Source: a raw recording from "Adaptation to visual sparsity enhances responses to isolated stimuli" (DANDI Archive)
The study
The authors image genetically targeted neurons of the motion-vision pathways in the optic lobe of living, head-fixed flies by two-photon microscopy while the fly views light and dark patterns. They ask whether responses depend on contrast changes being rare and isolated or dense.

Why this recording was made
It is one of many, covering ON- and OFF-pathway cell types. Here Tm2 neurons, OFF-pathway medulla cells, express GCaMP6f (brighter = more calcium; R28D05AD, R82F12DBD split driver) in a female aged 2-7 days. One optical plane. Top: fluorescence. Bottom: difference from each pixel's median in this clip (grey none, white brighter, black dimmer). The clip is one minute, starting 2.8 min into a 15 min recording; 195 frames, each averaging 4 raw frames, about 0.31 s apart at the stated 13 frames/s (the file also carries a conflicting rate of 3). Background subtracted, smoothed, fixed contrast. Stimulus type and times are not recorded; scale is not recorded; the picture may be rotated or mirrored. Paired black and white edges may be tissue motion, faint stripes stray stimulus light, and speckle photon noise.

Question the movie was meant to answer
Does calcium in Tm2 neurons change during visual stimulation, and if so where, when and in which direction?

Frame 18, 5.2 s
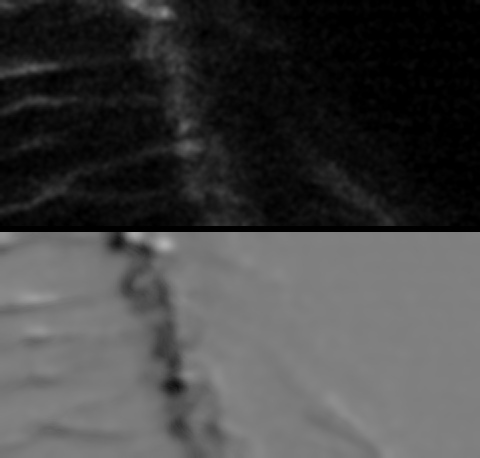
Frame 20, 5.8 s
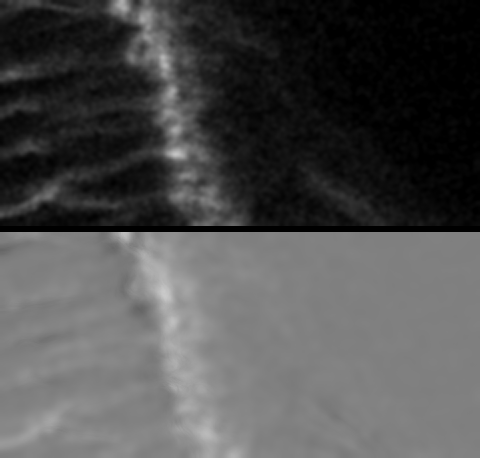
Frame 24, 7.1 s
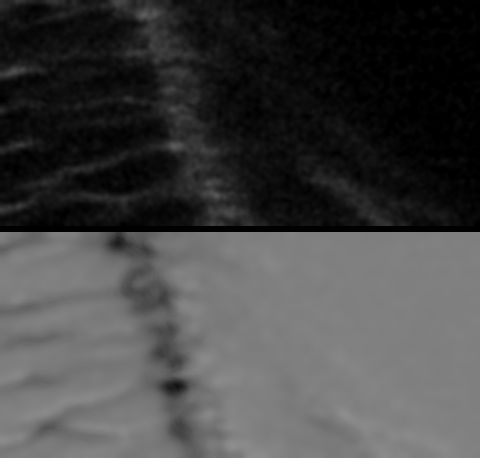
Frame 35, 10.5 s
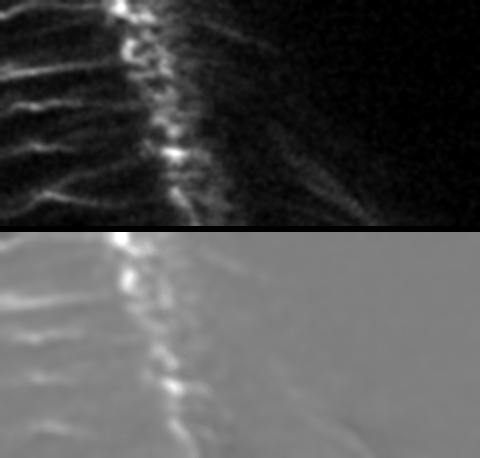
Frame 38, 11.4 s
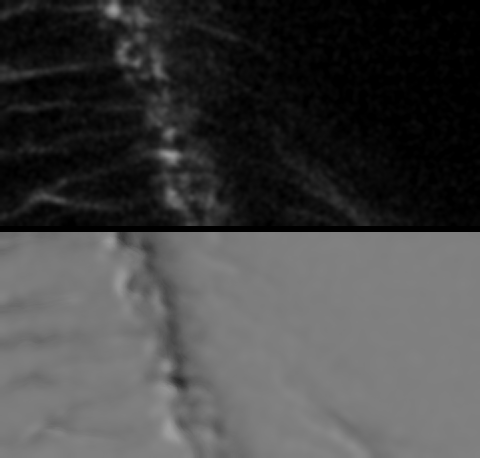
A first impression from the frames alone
Order of calcium recruitment along the layer reverses across the quiet spell. Before about 24 s the loop half usually brightens and dims about one frame before the far half (9.8 then 10.2 s, 16.6 then 16.9 s, and loop end first in the fall at 23.1-23.4 s). After the pause the far half leads (33.8 then 34.2 s, 37.8 then 38.2 s, 38.8 then 39.1 s, 56.3 then 57.5 s region). Neighbouring Tm2 columns view neighbouring points of space, so the simplest inference is one pattern moving in one direction, then the other. Scan order along the frame is fixed, so it cannot reverse the delay. A different second pattern, or tilt that changes its phase, remains possible.

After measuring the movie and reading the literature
Activity sweep along fly visual columns reverses direction
In one fly, brightening in a row of visual cells swept from the top of the picture to the bottom for about 26 seconds and then, around a short dim pause, from bottom to top; the simplest but untested cause is a picture moving one way and then the other.

The decisive test, matching to a stimulus log, cannot be run. What follows shows the reversal in one Tm2 clip; its cause is inferred.

Tm2 cells sit one per column in the medulla, and neighbouring columns view neighbouring points in space (established; retinotopy stated). A drifting pattern should brighten columns in turn, and a pattern drifting back should reverse the order.

I integrated brightness across the arbor layer at each row. Until about 26 s the loop (top) end leads by about 0.18 s; after the dim spell the far end leads by about 0.26 s. Delay rises along 15 of 15 strips before, and falls almost as regularly after (rank correlation +1.00 and -0.98). Short windows agree: 14 of 14 before about 24-28 s and 16 of 16 after 27.7 s, though they overlap and are not independent. Single events are noisier: top first in 15 of 22 (p = 0.13), then bottom first in 15 of 19 (p = 0.02). The first reader placed the switch at 24 s; it falls at about 26-30 s, and the delay is below one displayed frame.

Four-frame averaging does not create a lag or flip one in simulation, and a fixed scan order can only add a constant. Motion is the more serious worry: it correlates with brightness, and after the pause the lag is stronger in moving frames. The sign nevertheless holds without registration, in neurites, after motion regression and in still frames. Four of five frequency bands give similar delays; the highest does not.

Other flies are mixed. Tm2 rec_16123769 flips at two of two dim pauses, with events 13/14, 23/27 and 4/4 in the expected sense. In Mi1 rec_16123806, nine of nine successive responses alternate. Tm2 rec_16123925 shows no event order, and Mi1 rec_16123754 never flips. So the reversal is seen in three of five measured flies, this one included.

Stimulus motion one way and then the other explains this best. Brightness statistics also change between epochs, so the second pattern may differ in kind. The source paper was not found. The nearest paper opened, PMC11450186, already images Tm2 following drifting gratings. The finding is real, expected and of modest interest, chiefly as a way to recover missing stimulus timing from the images.

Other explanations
1) Tissue motion or tilt (about 4 %). For: shifts correlate with brightness by up to 0.41; motion terms explain 55-66 % of variance before and 32-35 % after the pause; after the pause the asymmetry is twice as large in moving as in still frames (-1.31 against -0.63). Registration may itself be pulled by activity. Against: the sign survives without registration and in neurites, after regressing motion out (+0.25, -0.29 s) and in still frames (+0.75, -0.63). No tissue marker channel exists, so focus change is not fully excluded.
2) Fixed scan order (<1 %): cannot change sign; may add a constant of about -0.04 s (inference).
3) Aliasing of a fast periodic stimulus (about 3 %). For: the top band (1.3-1.6 Hz) disagrees, +0.39 s at low consistency (0.41) and -1.0 s at 0.92, so nothing can be said near the 1.6 Hz limit. Against: four lower bands agree.
4) A different or oblique second pattern changing phases without reversing (about 3 %). The changed statistics keep it open; a broadband graded ramp makes it unlikely.
5) Intrinsic wave or adaptation-driven timing (about 2 %). Against: paced flips in two other flies.

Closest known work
Nearest: PMC11450186 (opened by passages). Tm axon terminals including Tm2 imaged to drifting 1 Hz gratings; for moving OFF edges, L2, L3 and T5 traces averaged after aligning each terminal's peak. Same: Tm2 follows drifting patterns; terminal peaks need aligning. Differs: no order along the layer or reversal in the passages read. What is left here is a lag map in one Tm2 clip, expected rather than new.
PMC8371135 (opened by passages): local receptive fields of T5 inputs; no population lag map in the passages read.
PMC10882054 (opened by passages): columns tile visual space retinotopically, the premise here.
PMC5582866 (opened by passages): neighbouring columns stimulated in sequence while recording T4/T5.
PMC13211874 (opened by passages): nothing relevant in the passages returned.

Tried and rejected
Needed tests that cannot be run: alignment with a stimulus log; lags per varicosity in raw 13 Hz frames; a calcium-independent channel for focus.
Run: replay of epoch 1 in epoch 2, forwards or time-reversed, gave best correlations of only 0.37 and 0.39, so no evidence of the same sequence. Motion regression, still frames, neurites and unregistered data did not remove the reversal.
Four-frame averaging: a common synthetic 13 Hz signal averaged by 4 gave zero lag (-0.01 to 0.01 s), and true lags of +0.23 and -0.23 s were returned with the right sign. Averaging, cropping and smoothing are the same in both epochs and cannot flip a sign. The one-minute excerpt does limit the claim to a single switch.
Against my reading: Tm2 rec_16123925 has events split 5/8, 11/23 and 2/6 top-first, with weakly related ends (0.12-0.42). Strip delays there do trend with position (rank correlation +0.41, +0.74, -0.56; 17 strips), so a weak flip is neither shown nor excluded. Mi1 rec_16123754 shows lags of -0.01 to -0.21 s with no flip in 9 of 9 windows. T4/T5 was not measured because it has no single layer axis in view.

